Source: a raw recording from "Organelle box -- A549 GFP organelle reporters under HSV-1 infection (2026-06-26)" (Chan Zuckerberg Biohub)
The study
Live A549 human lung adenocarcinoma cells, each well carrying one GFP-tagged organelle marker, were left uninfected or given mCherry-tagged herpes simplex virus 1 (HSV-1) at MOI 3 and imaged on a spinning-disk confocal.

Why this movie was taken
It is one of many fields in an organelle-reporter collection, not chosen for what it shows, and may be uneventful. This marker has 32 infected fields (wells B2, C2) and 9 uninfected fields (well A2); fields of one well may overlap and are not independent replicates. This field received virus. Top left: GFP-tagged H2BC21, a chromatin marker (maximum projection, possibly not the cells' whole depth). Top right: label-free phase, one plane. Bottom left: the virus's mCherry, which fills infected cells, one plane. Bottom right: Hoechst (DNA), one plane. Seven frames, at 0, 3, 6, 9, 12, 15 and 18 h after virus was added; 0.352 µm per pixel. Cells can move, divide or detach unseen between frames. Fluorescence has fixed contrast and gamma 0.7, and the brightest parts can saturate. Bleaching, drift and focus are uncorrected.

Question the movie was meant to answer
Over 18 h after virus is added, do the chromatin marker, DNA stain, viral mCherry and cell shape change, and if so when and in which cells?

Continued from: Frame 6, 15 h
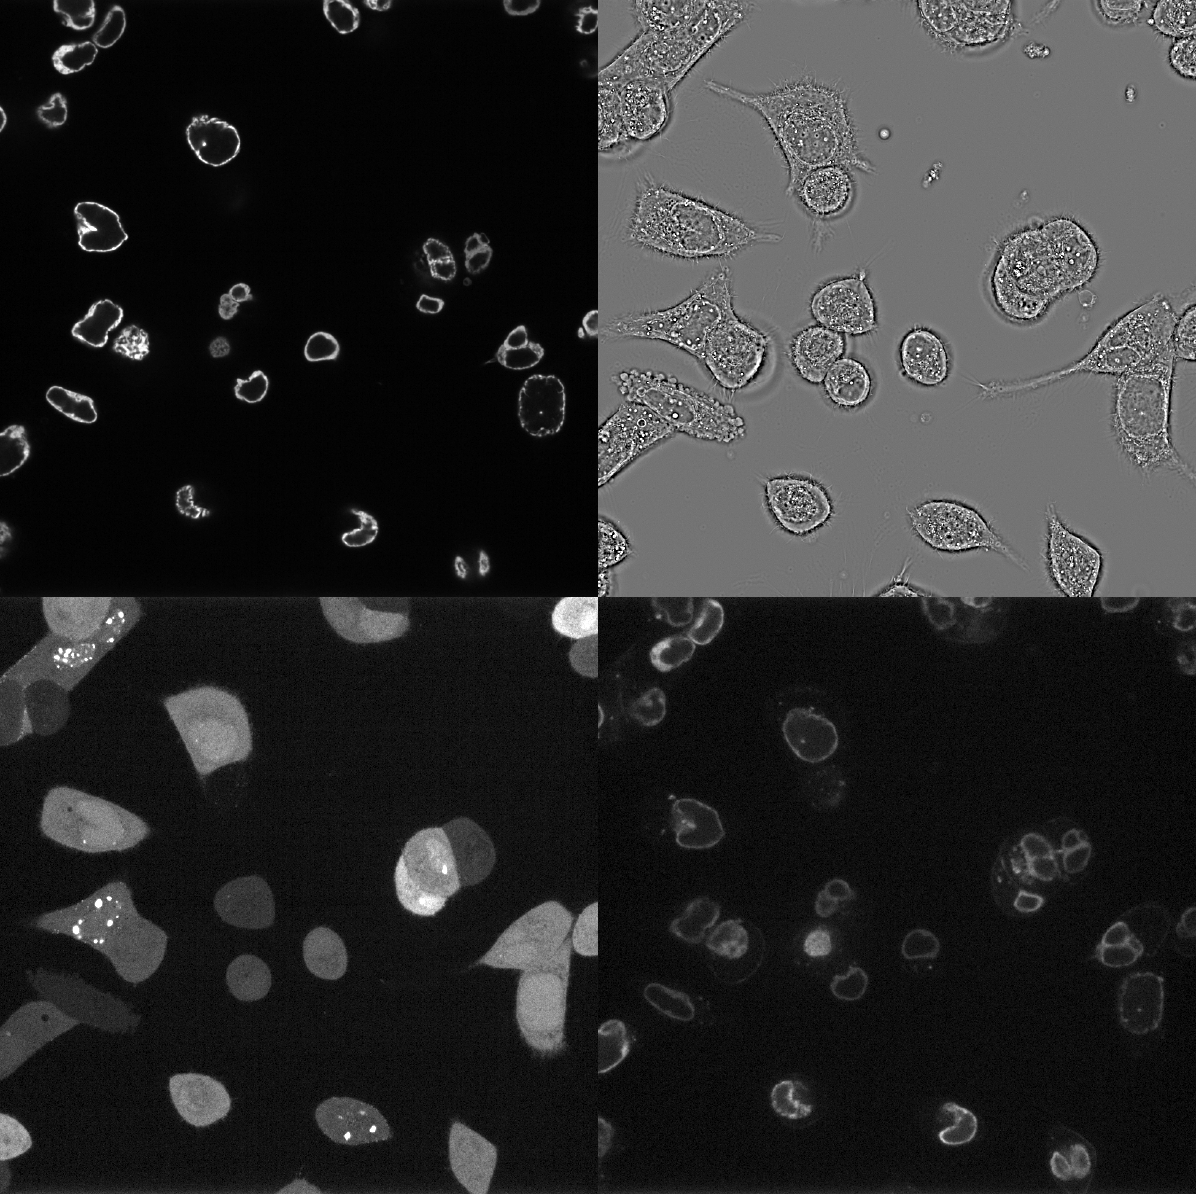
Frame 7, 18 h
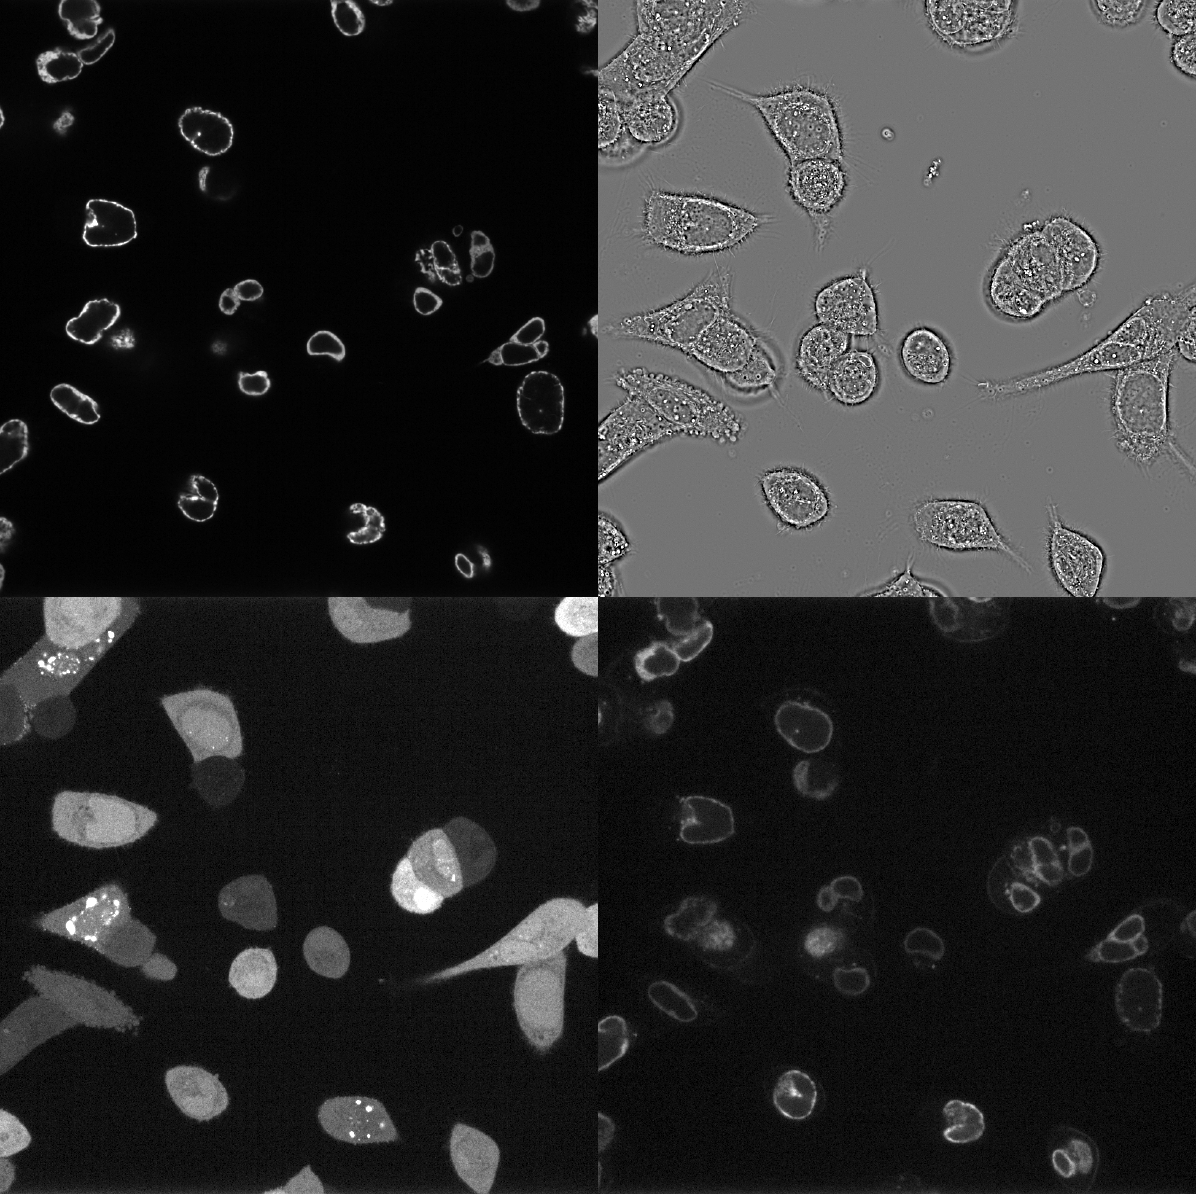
Infection now continues mainly as reporter accumulation, while a few nuclei become compact or hard to see. In the lowest central-cluster cell and the blebbing cell, mCherry has risen about fourfold in both since 15 h, after their chromatin cleared, and the first remains the brighter. The rounded cell beneath the upper spindle cell, a bare trace at 15 h, is now clearly though faintly positive, its H2B and Hoechst forming a crescent, so viral expression begins very late in some cells.

In the left pair's right-hand cell, H2B has shrunk to a small clump and the Hoechst profile is smaller and clumped, yet mCherry has hardly changed. Retained reporter argues against the cell leaking its contents. Nuclear collapse remains possible, but a rounded nucleus rising so that only its cap is sampled would look the same. A brighter lobe beside it may be a bleb or a separate cell. A nucleus in the upper-left group has likewise become smaller and crumpled in a rounded cell, with the same uncertainty. The blebbing cell's neighbour keeps both its H2B rim and a steady mCherry level, so its reporter has reached a plateau.

The left partner's puncta have enlarged, consistent with continuing aggregation or vesicle accumulation. Most infected cells remain attached; the Hoechst-bright, H2B-dim cell is still mCherry-negative.

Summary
HSV-1 uses the host nucleus for transcription and genome replication, and its replication compartments can push host chromatin to the nuclear edge. At 0 h, H2B and Hoechst fill the nuclei and most cells are spread, with no detectable mCherry. By 3 h one island cell is faintly positive with a hollow nucleus, and several negative cells have retracted. At 6 h expression appears in several more cells. Their H2B and Hoechst retreat together into rims, so DNA moves with its histones. One retracted cell has a split nucleus by 6 h and is multilobed, hollow and faintly positive at 9 h; whether it tried to divide is unresolved. By 12 h the left spindle cell's several cavities have become one in an enlarging nucleus. Later cells follow through 15-18 h, including the blebbing cell. By 18 h most followed cells express mCherry and remain attached, while a few nuclei look compact or lose H2B, possibly because rounded cells leave the imaged depth. Viral compartments are the likeliest cause of clearing but carry no label here.

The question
Yes, all four change. mCherry and chromatin clearing first appear together in an island cell at 3 h, spread at 6 and 9 h, and reach late cells at 15-18 h. Scored automatically, nuclei with a cleared interior rise from 3% at 3 h to 44% at 9 h and 78% at 18 h; in two uninfected fields they never exceed 4%, and two other infected fields reach 54% and 71%. Shape changes earlier: cell cover falls from 60% to 54% by 3 h and 42% by 18 h, whereas uninfected fields gain cover and cells keep dividing, so retraction goes with virus addition. Afterward shape follows infection poorly: positive cells can be spread, tapered or rounded. Overall Hoechst dimming also occurs without virus and is not a viral effect by itself. The 3 h sampling blurs onset and cell identity, and limited depth leaves probable nuclear collapse unproven.

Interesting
1. Reporter level and chromatin clearing are uncoupled. The left pair's left cell opens large chromatin voids at 9 h with at most a trace of mCherry, and the blebbing cell is hollow while faint at 15 h, whereas the bright upper spindle cell stays partly filled until 12 h. Cell-cycle state or genome number may set the pace; elsewhere, HSV-1 reporter onset varies by more than 3 h between cells even at MOI 5 (PMC5671993). The mismatch is clear, the cause unknown. Test: label viral replication compartments (ICP8) and cell-cycle stage, image every 15 minutes, and block viral DNA synthesis.

2. mCherry puncta form in only some expressers, and those in the left pair enlarge from 12 to 18 h. They may be vesicles, aggregates or assembly sites. Their presence is certain, their identity not. Test: co-label lysosomes, Golgi and capsids, and compare untagged mCherry.

3. The Hoechst-bright central cell never becomes detectably positive. Its nucleus was already Hoechst-bright and relatively H2B-dim from 0 to 9 h, with steady texture; its H2B then falls about sixfold as the cell rounds, so depth may explain much of the loss. It may have escaped infection, resisted it or been damaged; confidence is low. Test: track it in z-stacks, then stain for ICP4, viral DNA and death markers.

